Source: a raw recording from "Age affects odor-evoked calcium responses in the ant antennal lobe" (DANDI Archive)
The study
The authors image calcium in the antennal lobe of living clonal raider ants (Ooceraea biroi) given general odorants, alarm pheromones or paraffin oil solvent, at about two weeks (nurse-like) or two months old (forager-like), to ask whether odour coding differs with age.

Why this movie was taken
It is one of many recordings in that comparison, not chosen for what it shows. A 61-day-old clonal line B worker received 3% 4-methyl-3-heptanol, an alarm pheromone, triggered from 2.4 to 7.4 s. GCaMP6s in Orco-positive olfactory sensory neurons reports calcium in their axons in the glomeruli. Right antennal lobe; up is lateral, right anterior, though the picture may be rotated or mirrored. Top row: mean of 4 planes 25-70 µm deep; bottom: 4 planes 85-130 µm. Left: fluorescence. Right: dF/F against the first 3 volumes (dark grey none, brighter a rise, black a fall). Two-photon, 40 volumes 1.21 s apart, 0-47.18 s; 0.385 µm pixels. Only 8 of 33 planes are used, so some glomeruli are missed. Planes are aligned in x and y, but depth motion remains and can cause flicker or mottling; slow dimming can be bleaching. Contrast differs between rows.

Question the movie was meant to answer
Does calcium in the antennal lobe of this older ant change around the odour stimulus, and if so where, when and for how long?

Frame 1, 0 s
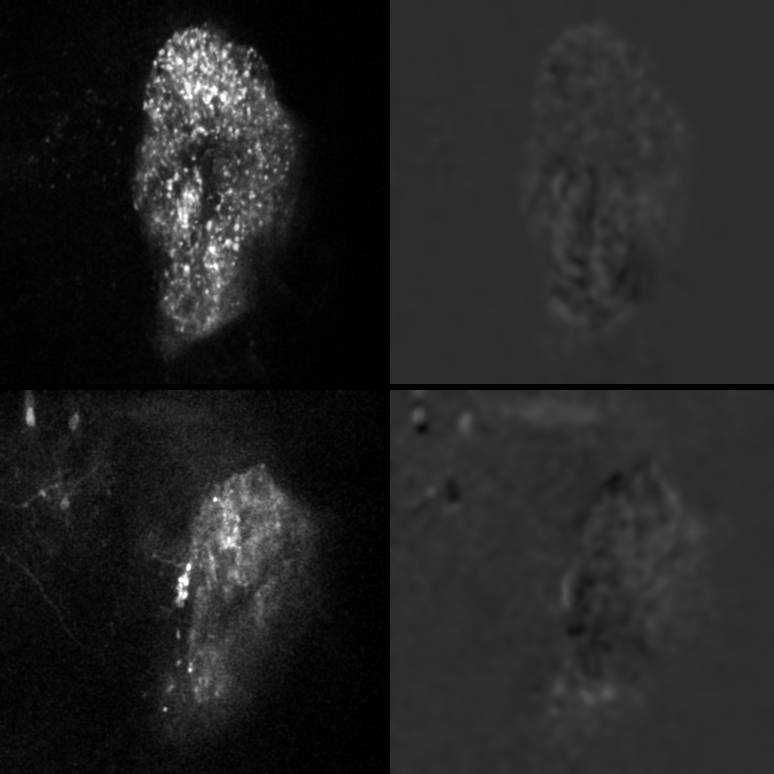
The antennal lobe is the ant's first olfactory relay. Olfactory sensory neurons in the antenna, with receptors built on the co-receptor Orco, send axons into it, and in insects axons carrying the same receptor generally converge on one glomerulus. There they synapse onto projection neurons and local interneurons, which are not the labelled cells here. When an odorant binds, spikes reach the axon terminals, calcium enters through voltage-gated channels and drives transmitter release; GCaMP6s reports that calcium with a slow decay. Clonal raider ants have roughly 500 glomeruli, and earlier work found that alarm pheromones activate only a few. The experiment asks whether 4-methyl-3-heptanol still evokes such input at 61 days, an age when workers are forager-like.

The lobe is now at rest, 2.4 s before odour. Resting GCaMP6s fills it, with dense puncta in the superficial planes that are probably axonal varicosities, and weaker, more fibrous signal deeper. Rounded bodies and thin processes outside the deep lobe may be other labelled cells, or autofluorescent tissue. dF/F is close to baseline, as expected since this volume helps define it. Paired light and dark edges, and probably the faint patch at the deep medial end, fit small tissue movement better than glomerular activation.

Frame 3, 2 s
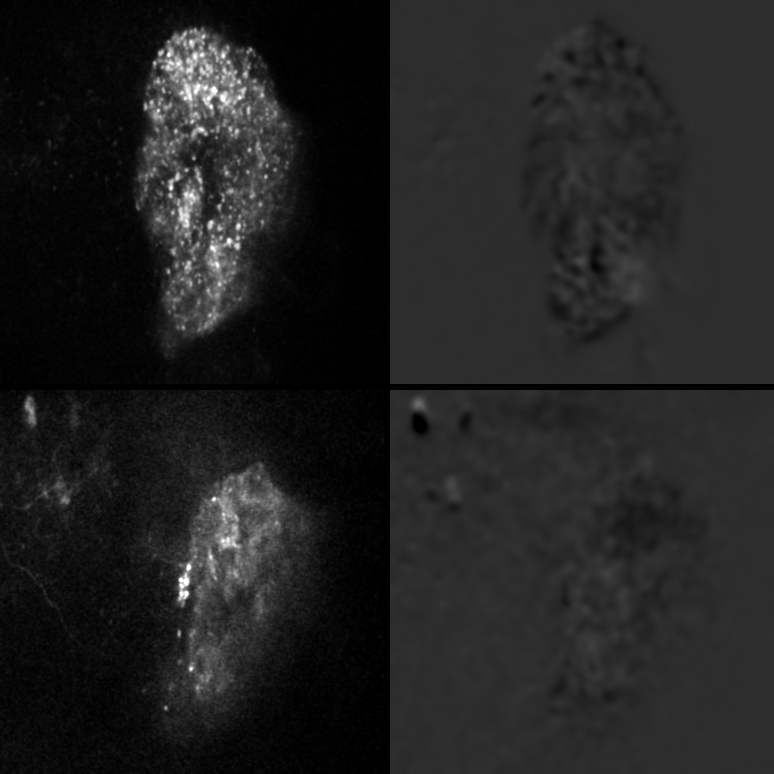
The sensory axons show no clear calcium response yet. The lobe is still at its resting level as the odour valve is triggered at about 2.4 s, and the vapour probably still has to travel to the antenna before receptors can bind it. This volume is also the last of the three that define the baseline, so any very early rise would be partly hidden in it.

The interval does show how large non-odour fluctuations are. The deep medial patch noted earlier was weakly raised at 0 s, slightly below baseline a volume later and near neutral now, which supports tissue movement over glomerular activation. The compact bodies outside the lobe swing between rise and fall in paired patches, as structures shifting through the imaged planes would. The broad, faint dip in the deep anterolateral lobe and the slight rise at the superficial anteromedial edge are similarly weak. A real odour response should be stronger, confined to a glomerulus and sustained over several volumes.

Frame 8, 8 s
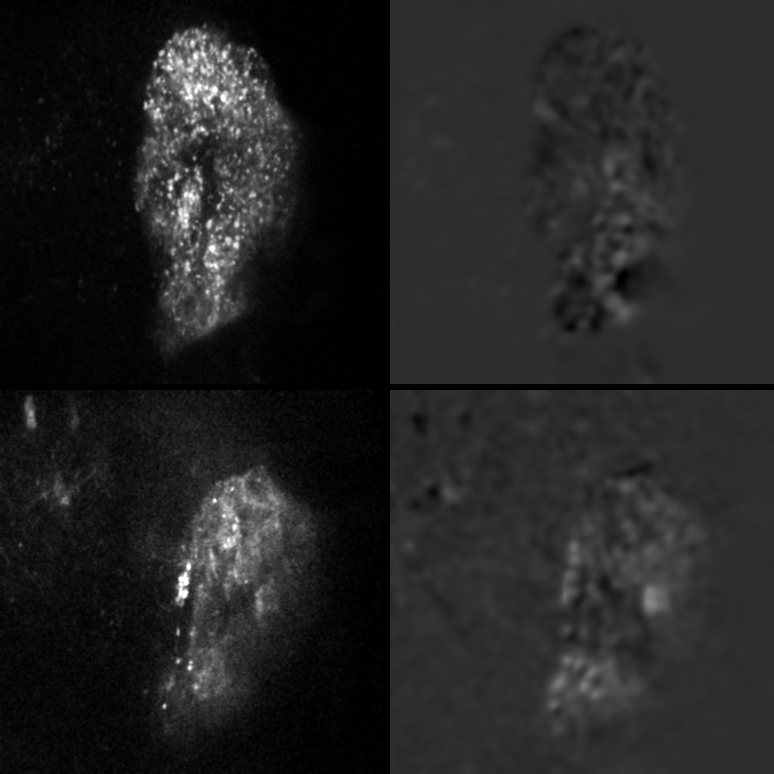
A small group of sensory axons is probably responding. At 8 s a compact patch about 8 µm wide, near the anterior edge of the deep lobe, climbs from about 10% to nearly 50% above baseline within one volume, in raw fluorescence as well as dF/F. Axons sharing one receptor would fill one glomerulus like this, in line with the sparse alarm-pheromone input known from this species. The rise comes about 6 s after the trigger and just after it ends. Slow delivery of the vapour could explain the delay: in a second trial of this pheromone in the same ant, the matching glomerulus is also raised by 8 s.

Tissue movement is still a rival. From about 4 s, the deep lobe's posterior edge and medial end brighten while its lateral rim darkens, and the medial end brightens again now, a pattern that fits a shift better than odour input. However, a faint crescent marked this glomerulus before the odour, so it was not carried in from elsewhere, and it gains far more than its surroundings. The superficial anteromedial margin also brightens by about 20%, beside a new loss, so either tissue displacement or a second glomerulus could lie there. Persistence independent of these edges would favour calcium.

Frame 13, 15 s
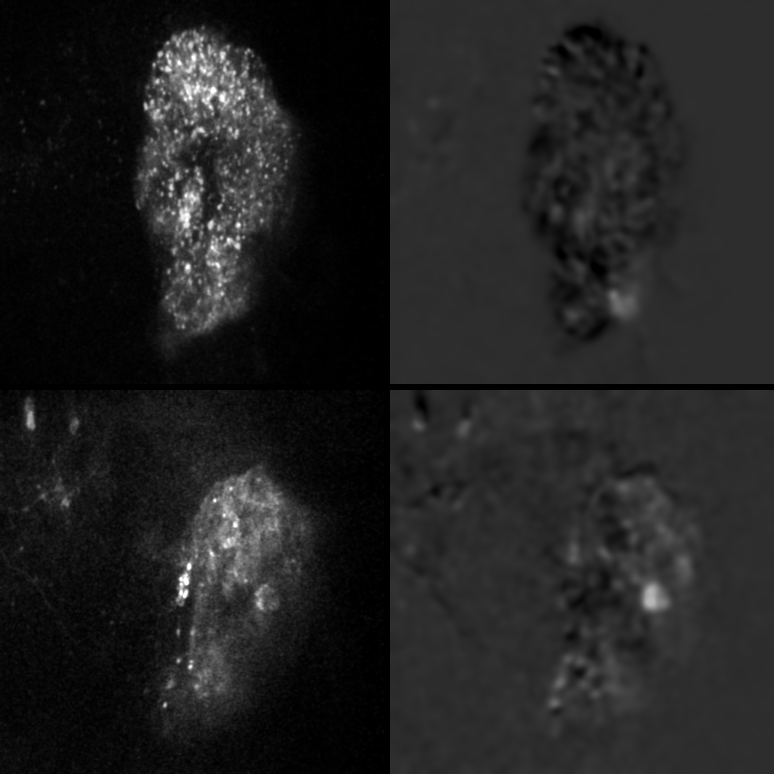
The sensory axons of the deep anterior glomerulus probably hold raised calcium. They stay about 35-55% above baseline from 8 to 13 s, with a slight dip around 10 s, then reach about 75% at 15 s. Over the same time the medial end flickers up and down and twice falls nearly to baseline without taking the glomerulus with it. That independence favours calcium over the lobe-wide movement. So do two controls in this ant: a repeat pheromone trial gives a gain in the matching glomerulus that also peaks at about 15 s, whereas in a paraffin oil trial the nearest matching structure rises by about 20% with its surroundings and is back at baseline by 12 s.

The rise continues over 7 s after the trigger ended, longer than GCaMP6s decay alone should explain, so lingering pheromone or prolonged receptor neuron firing probably sustains it. In another, younger ant given 3-hexanone on the same schedule, input begins by 5 s and is still near its maximum at 15 s, so outlasting the trigger is not unusual in this preparation. Small depth drift may add to the 15 s peak: in raw fluorescence the structure changes from a crescent to a ring, either axon terminals lining the glomerular rim or a new optical section.

A compact gain at the superficial anteromedial margin holds at about 20-45% and is also strongest at 15 s. It may be a second glomerulus, though the same spot earlier showed paired gain and loss. The rest of the superficial lobe dims, consistent with bleaching or depth shift rather than broad activation.

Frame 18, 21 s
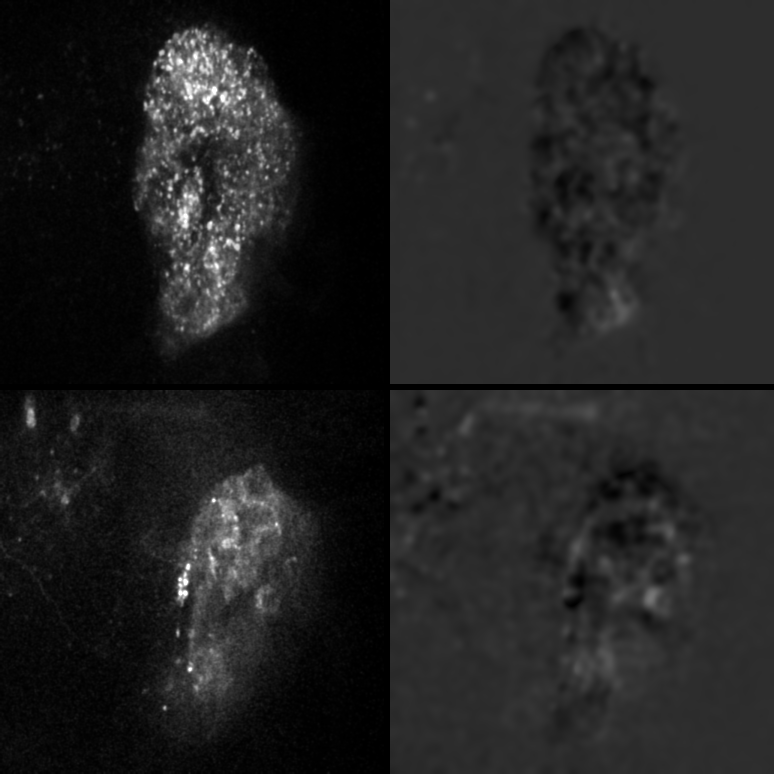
The sensory axons of the deep anterior glomerulus lose some of their calcium signal after the 15 s peak, then hold at a plateau. Their dF/F falls to about 45% above baseline at 16-17 s and stays near 35% from 18 to 21 s, about 13 s after the trigger ended, mainly as a crescent on the posterior side. Falling receptor neuron firing, with calcium extrusion and slow GCaMP6s unbinding, could explain the drop, and continued weaker input could explain the plateau.

Movement prevents a clean reading of that decay. The fall begins by 16 s, before the strongest new shift, but from 18 s the deep lobe's lateral rim darkens beside a brighter inner arc, as if the edge moved inward. A faint linear structure lateral to the lobe, present at 0 s, also returns to the planes at 21 s. The medial gain, strongest near 19 s, fits the same shift.

The superficial anteromedial gain varies between about 25 and 45% and spreads, but is not lost, so a second responding glomerulus there remains possible. The superficial lobe partly recovers from its 15 s dimming, so bleaching alone cannot explain that dip.

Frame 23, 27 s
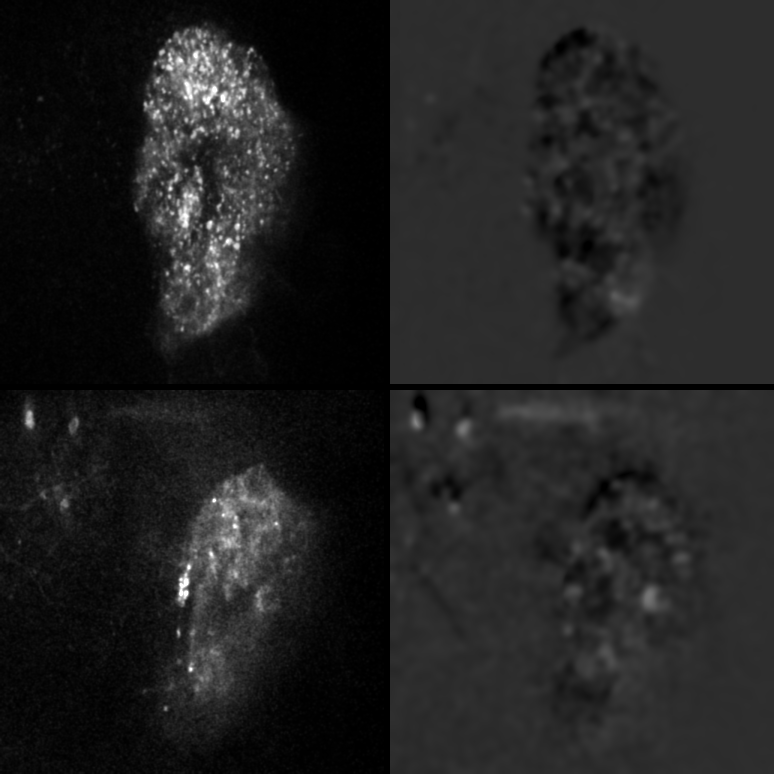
The sensory axons of the deep anterior glomerulus show no steady return to rest. Their dF/F rises to about 50% above baseline at 23 s and over 70% at 25 s, then drops to 37% by 27 s, about 19 s after the trigger ended. Lingering pheromone or repeated receptor neuron firing could keep calcium raised for this long, but a single brief calcium rise with GCaMP6s decay could not.

Tissue movement probably shapes the peaks more than the plateau beneath them. At 25 s the medial end and posterior edge brighten with the patch, then fade with it, so part of that peak is shared. Yet at 27 s the medial end has fallen below baseline while the glomerulus stays well above it, so the sustained part still behaves independently. The compact bodies outside the lobe show paired loss and gain from about 22 s, and the lateral rim stays dark, as expected if the tissue now sits slightly displaced. The glomerulus is again mainly a posterior crescent in raw fluorescence, so its section may have changed.

The superficial anteromedial gain flares to about 50% at 23 s and falls back to about 25%, leaving a second response possible but entangled with movement of that margin.

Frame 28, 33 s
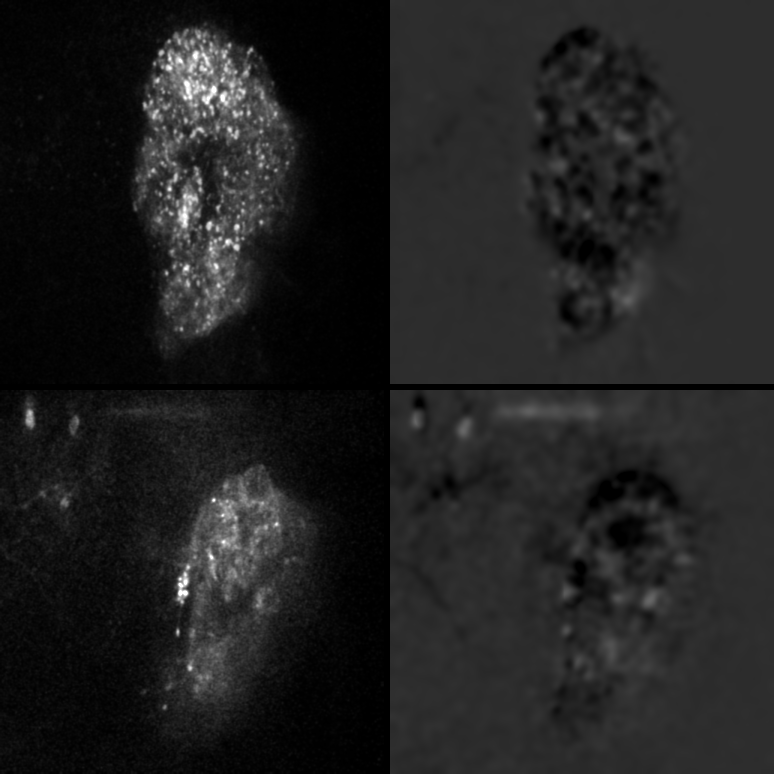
The sensory axons of the deep anterior glomerulus are probably moving back toward resting calcium. Their dF/F is about 46% above baseline at 28 s, then steps down to about 25% by 33 s, while in raw fluorescence the crescent fades to a small dim patch. At 31 s the medial end brightens again but the glomerulus does not follow, so the two are not rigidly linked. Reduced receptor neuron firing and calcium clearance would fit, although a glomerulus sliding out of the imaged planes would look similar.

That drift is growing. The lateral rim darkens over a wider band, and a second, glomerulus-sized loss deepens inside it through 31 s. Inhibition of receptor neuron terminals could not easily produce a loss following the lobe's border; tissue leaving the planes could. Paired signals at the outlying bodies weaken at 29-30 s and partly return, so the tissue has not settled.

The superficial anteromedial gain persists weakly, at about 20%, and becomes diffuse, so it still cannot be firmly called a second response.

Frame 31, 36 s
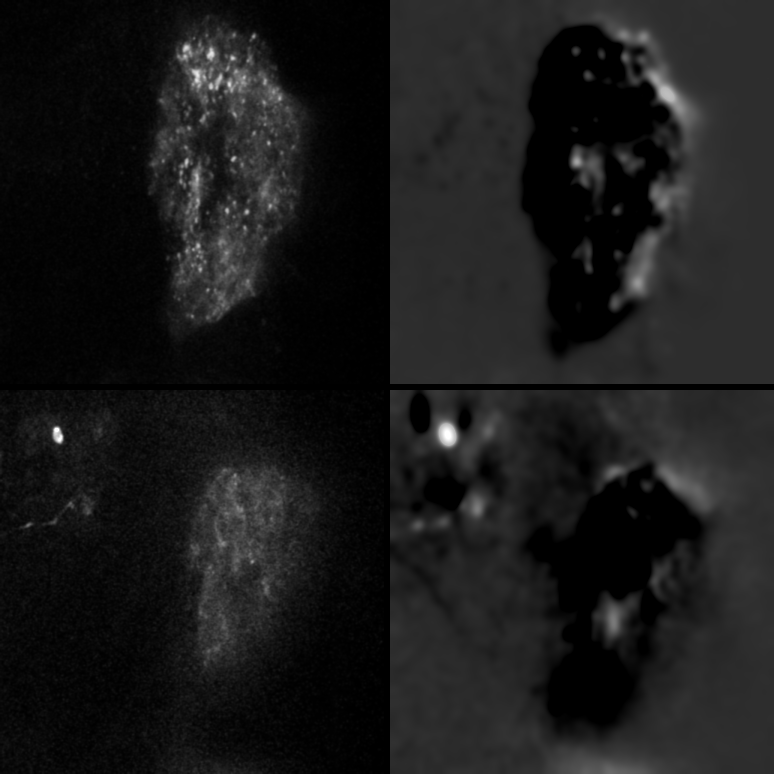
The ant's brain probably lurches inside the head between 35 and 36 s, so this last volume reports tissue position rather than axonal calcium. Fluorescence falls across nearly the whole lobe within one volume, while a bright margin appears along its anterior side, as expected if the lobe slid forward by several micrometres and also changed depth. The bright puncta along the deep posterior edge vanish, and outside the lobe one intense body and a thin process replace the earlier pair. Cleared calcium or inhibited receptor neurons could not rearrange unrelated structures like this. Muscle contraction in the head or gut movement is a plausible cause; nothing here ties it to the pheromone, about 29 s after the trigger ended.

Before the lurch, the deep anterior glomerulus is still about 20% above baseline at 34 s, much as at 33 s, then is within 10% of baseline at 35 s. That fits the return to rest proposed at 33 s, but so sharp a last step, as the whole deep lobe dims slightly, may partly be tissue leaving the planes. The new deep central gain at 36 s is not evidence of a second response.

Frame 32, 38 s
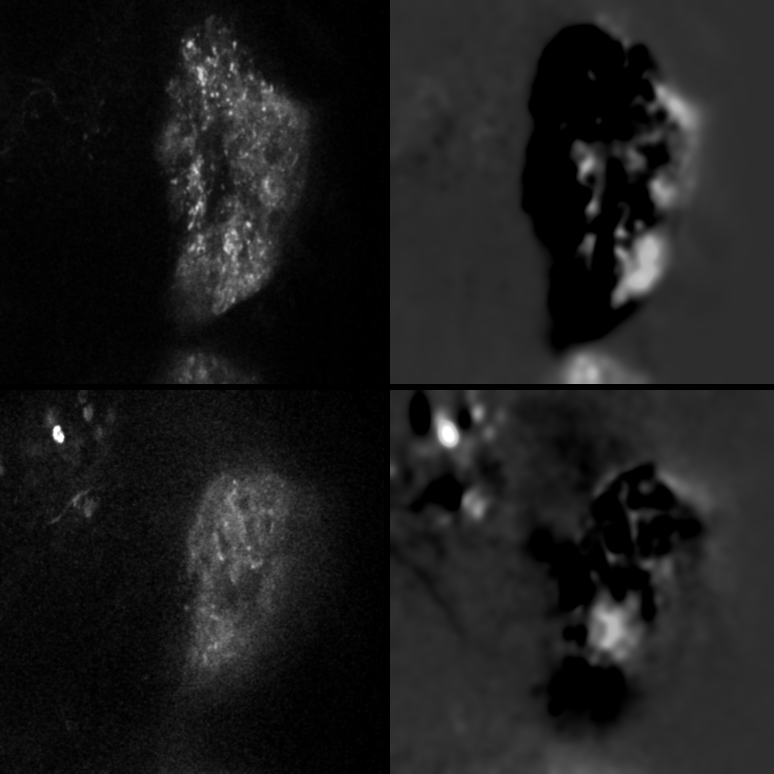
The ant's brain has not returned to its earlier position one volume after the lurch. It is still moving, so fluorescence mainly reports which tissue lies in each plane. A rounded, punctate mass enters the superficial planes beyond the lobe's medial end, where only dark space lay before. It is probably the edge of the opposite antennal lobe, which is innervated by its own antenna's sensory axons. Only a faint glow marked that side in the deep planes at 36 s. Fine processes also appear lateral to the superficial lobe, resembling those seen deeper. Both changes suggest that the superficial planes now sample deeper tissue, as if the brain had risen toward the objective.

The deep central and superficial anteromedial gains strengthen, but they probably mark bright neuropil replacing dimmer tissue. They arise during this movement, about 30 s after the trigger ended, and are not evidence of odour-driven calcium. Since the baseline now compares different tissue, whether the anterior glomerulus stays at rest cannot be judged.

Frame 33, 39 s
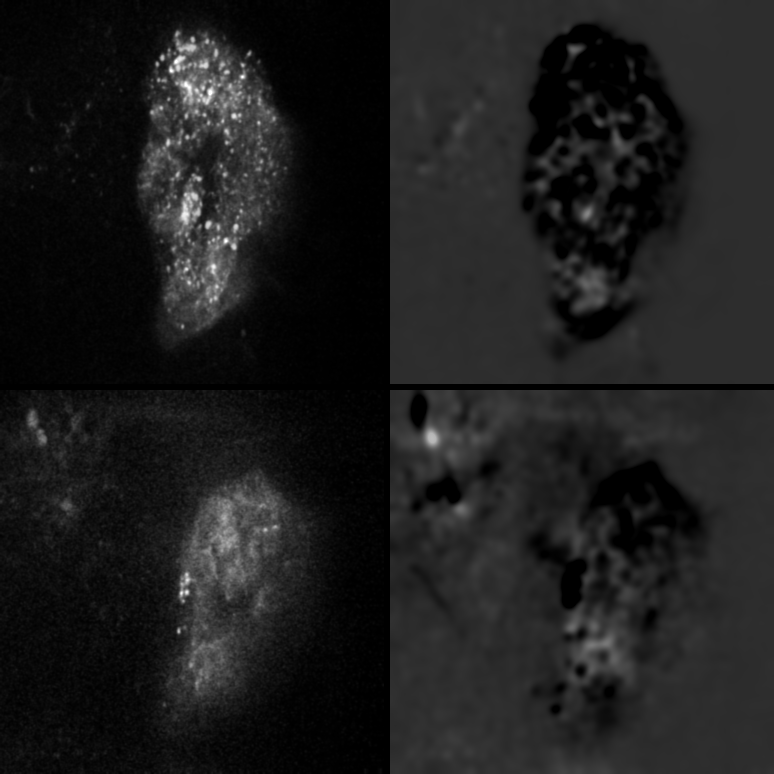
The ant's brain now swings back toward its earlier position, though not fully. Within one volume, the mass beyond the medial end, probably the opposite antennal lobe, leaves the superficial planes. Puncta reappear along the deep lobe's posterior edge, where they had vanished at 36 s, and the intense body outside the lobe gives way to dimmer ones. Such a reversal suggests a transient displacement, perhaps from head muscle or gut movement, with the tissue recoiling afterward.

The sensory axons' apparent gains reverse with it: the superficial anteromedial gain largely collapses and the deep central one weakens, supporting movement rather than a late calcium response. The superficial lobe's near-solid loss breaks into fine mottling, as expected when individual varicosities sit slightly off their baseline positions. Fine processes lateral to it and persistent loss around its margin show that the return is incomplete.

The deep anterior glomerulus shows no distinct renewed gain, but this misalignment could still hide residual calcium.

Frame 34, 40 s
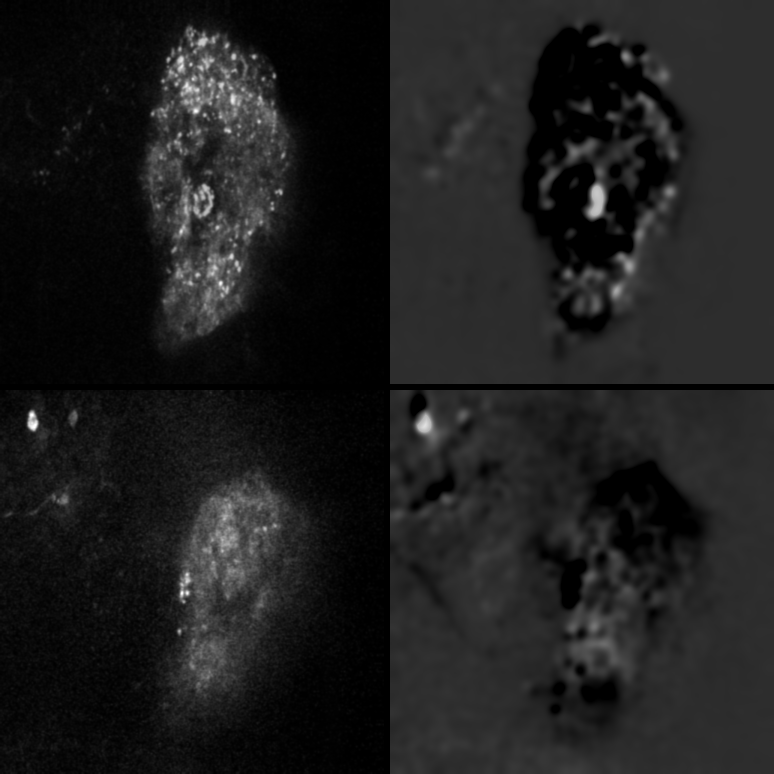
The ant's brain is moving again rather than settling. In the superficial planes the antennal lobe slides about 4 µm forward: sensory axon puncta along its anterior edge now show gains, while its posterior border stays dark. In the deep planes the lobe hardly changes, but the intense body and thin process lateral to it return, much as at 36 s. Depths probably move by different amounts, or shift partway through a volume, so the 39 s recoil was only one phase of an irregular movement.

The sharpest gain, in the middle of the superficial lobe, is probably a displaced glomerulus. Its axon terminals form a bright ring, but a compact bright structure was already there a volume earlier, slightly more posterior, and losses flank the gain. A calcium rise within it cannot be excluded, but coming about 33 s after the trigger ended, it is poor evidence for an odour response. A narrow superficial anteromedial gain reappears in line with the brightened anterior edge, as the forward slide alone would produce, and the deep anterior glomerulus shows no distinct renewed rise.

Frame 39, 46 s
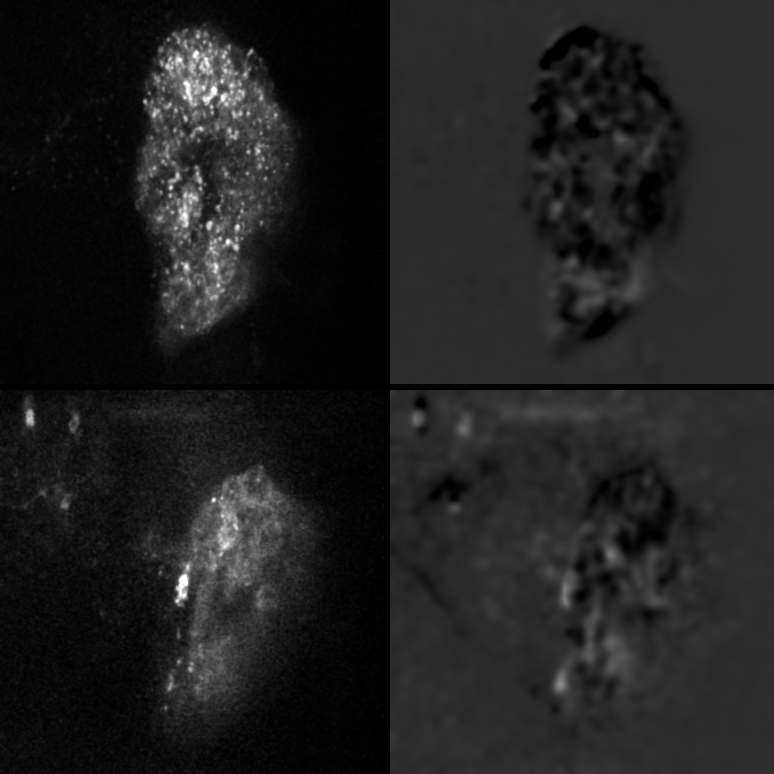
The ant's brain largely settles back toward its baseline position, in steps rather than smoothly. It stays displaced through 42 s, when the superficial lobe slides farther forward and its anteromedial gain broadens. It then recoils by 44 s, pauses, and realigns further between 45 and 46 s. The superficial lobe's heavy loss thins to weak mottling as its axonal fluorescence recovers, so bleaching or suppressed receptor neuron firing cannot explain most of that loss. Outside the lobe, the single intense body again gives way to two dimmer ones, and puncta return along the deep posterior edge.

The mid-lobe ring glomerulus supports displacement over a calcium response: its gain holds from 40 to 42 s, drops as the lobe recoils, and is essentially gone at 46 s, when the ring looks more like an elongated cluster of puncta. The deep anterior glomerulus is faintly visible again, about 15% above baseline, little more than its fluctuations before and during the trigger. Its axons are therefore probably near rest about 39 s after the trigger ended, though a small residual signal could remain.

